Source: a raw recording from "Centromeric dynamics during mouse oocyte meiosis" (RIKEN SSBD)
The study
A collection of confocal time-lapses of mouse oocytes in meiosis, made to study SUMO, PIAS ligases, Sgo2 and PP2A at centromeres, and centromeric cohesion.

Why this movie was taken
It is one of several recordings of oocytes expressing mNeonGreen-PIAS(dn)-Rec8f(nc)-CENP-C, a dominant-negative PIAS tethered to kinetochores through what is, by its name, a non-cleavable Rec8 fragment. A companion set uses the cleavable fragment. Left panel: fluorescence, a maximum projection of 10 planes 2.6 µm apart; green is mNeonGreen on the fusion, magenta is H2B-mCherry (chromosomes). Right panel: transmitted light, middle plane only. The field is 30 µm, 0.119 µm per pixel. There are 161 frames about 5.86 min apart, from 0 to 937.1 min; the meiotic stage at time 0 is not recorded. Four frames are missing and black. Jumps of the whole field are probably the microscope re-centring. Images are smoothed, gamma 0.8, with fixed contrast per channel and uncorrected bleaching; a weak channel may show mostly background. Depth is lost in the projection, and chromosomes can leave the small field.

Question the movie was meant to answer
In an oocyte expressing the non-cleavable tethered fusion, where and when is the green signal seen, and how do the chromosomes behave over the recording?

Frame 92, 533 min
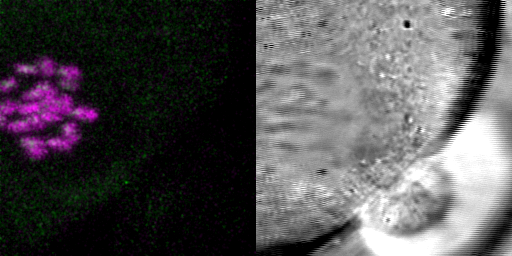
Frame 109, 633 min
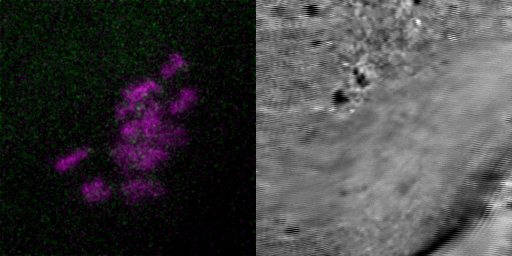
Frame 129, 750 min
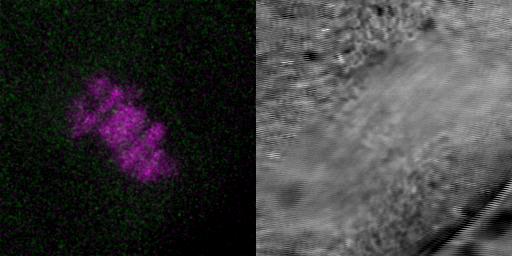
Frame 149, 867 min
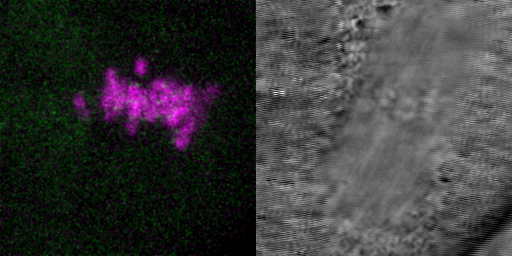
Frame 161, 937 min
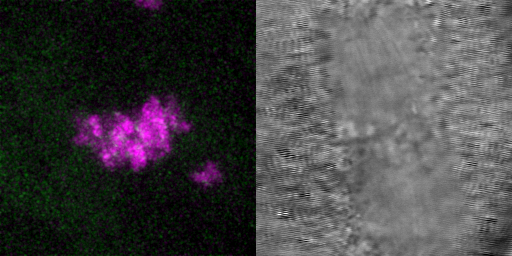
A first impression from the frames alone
Small chromosome bodies keep leaving the metaphase II plate on both sides, and some return, during a hold with no general anaphase II. Frames: one body lies off the plate at 767 min. Four lie off it at 808 min, two on each side. Some touch or rejoin the plate by 890-902 min, and new strays are present at 914 and 937 min. Most chromosomes stay in the plate throughout. Known: a chromatid without its sister cannot balance poleward pull and tends to oscillate. Inference: a few centromeres have probably lost sister cohesion while most kept it, or a few dyads are attached wrongly. Strays appear only about 20-40 min after the plate forms, so cohesion may give way under sustained tension rather than at anaphase I. The notes report strays with the cleavable linker too, so they may come from tethered PIAS(dn), imaging or long culture rather than from the linker.

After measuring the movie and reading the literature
Half-size chromosome pieces leave an egg's plate
In three of four mouse eggs that formed a readable metaphase II plate, including this one, small chromosome pieces carrying about half the signal of a whole sister pair sat away from the plate and some came back, which fits sister copies that came apart too early.

The test that would settle this, counting centromeres on each stray in 3D or on spreads, cannot be run on these projected movies, and no uninjected egg is available.

What is seen is firm. After the first polar body forms, the retained chromosomes gather into a metaphase II plate by frames 121-127. From frame 131 small bodies stand apart from it. They are detached in 18 of 30 readable frames, against one speck in the 18 before, and at 808 min there are four, two per side, 6-10 µm out. They form only nine tracks. Two go back to or near the plate, and new ones appear at the end. The plate never divides.

What they are is a good inference. Strays in frames 131-152 hold a median 3.4 % of the chromosome signal, and none of 25 reaches 5 %; isolated bodies of the clean L40 plate hold 5.2 %. The same measure reads 2.2-3.1 % for most separating dyads at anaphase I, where 2.5 % is expected, and the stray value hardly moves over four thresholds. That fits single chromatids. In L21 74 of 113 strays carry one green spot and 7 two. Against this, the three late strays in the main movie are 4.1-5.6 % and may be dyads, L35 has 11 of 114 at dyad level, and no dyad was seen to split. At stricter thresholds 7 of 17 prometaphase II bodies are also small, so some sisters may have been apart before the plate formed. That weakens the reader's idea that cohesion yields late under tension.

Strays are common in 2 of 3 other testable eggs, L21 (non-cleavable) and L35 (cleavable), and nearly absent in L40 (cleavable, same duration). L20 and L3 could not be tested. The claim covers these four eggs only, and says nothing about the linker.

The cause is untested. Published work says SUMO and PIAS are needed to maintain pericentromeric cohesin after anaphase I, citing Ding et al. 2018, the probable source, which I could not open. Premature sister separation is thus the expected result of the construct; culture, light and overexpression remain possible.

The maximum projection, smoothing and gamma could merge bodies, fake a return or bias signal shares. They cannot produce bodies that persist for many frames on both sides of a plate.

The nearest paper I opened shows the same behaviour after partial Rec8 loss, including about 62 % of misaligned chromatids returning. The finding is real and repeated, but ordinary for this perturbation.

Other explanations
1. Misattached whole dyads: about 12 % for frames 131-152 (0 of 25 at dyad level); about 50 % for 157-161.
2. Within the main explanation, cohesion already lost by anaphase or telophase I, visible only when chromatids leave: about 65 %; fits the published SUMO role and the small prometaphase II bodies, neither decisive.
3. Within it, gradual loss under metaphase tension: about 20 %; remainder undecided.
4. Long culture, light or overexpression regardless of PIAS: about 25 % as main cause. L40, same duration, is nearly free of strays, which argues it is not inevitable; one egg only.
5. Processing artefact: under 3 % for detached bodies, since they persist over consecutive frames and on both sides. Projection can fake a return or merge two bodies.

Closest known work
Nearest: PMC9858517 (passages opened). Partial Rec8 degradation in live metaphase II mouse eggs gives gradual sister separation, scattering, and about 62 % of misaligned chromatids return to the equator within 3 h. Same behaviour; differs in trigger (TRIM-Away, not tethered PIAS(dn)). What is left as new is only seeing it with this construct, which the source paper probably reports.
PMC12436617 (passages opened): single chromatids after meiosis I when separase is not inhibited; other trigger.
PMC8629431 (passages opened): single chromatids after loss of centromeric Rec8.
PMC3149067 (passages opened): partial, uncoordinated cohesion loss with single chromatids off the plate in held mitotic cells.
PMC5454377 (passages opened): premature sister separation in aged metaphase II eggs.
PMC8967304 (passages opened): post-ovulatory ageing and cohesin protection, fixed eggs.

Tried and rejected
Kinetochore side on strays: first test in L21 gave 55 plateward and 19 poleward; corrected axis and stricter peaks gave 24 poleward and 17 plateward, so no result. Next-step direction by green side: inconsistent. Body counts above 20 as proof of single chromatids: L35 reaches 27, but clean L40 reads up to 23 and main only 23, so suggestive at most. My earlier within-egg comparison with frame 109 alone (6.2-7.6 %) was selective: frames 108 and 110 also held bodies of 1.3-4.8 %, so it is replaced by a check. Oscillation period: L35 tracks flip sides with the fitted axis, so none is given. Linker effect: L35 and L40 disagree.

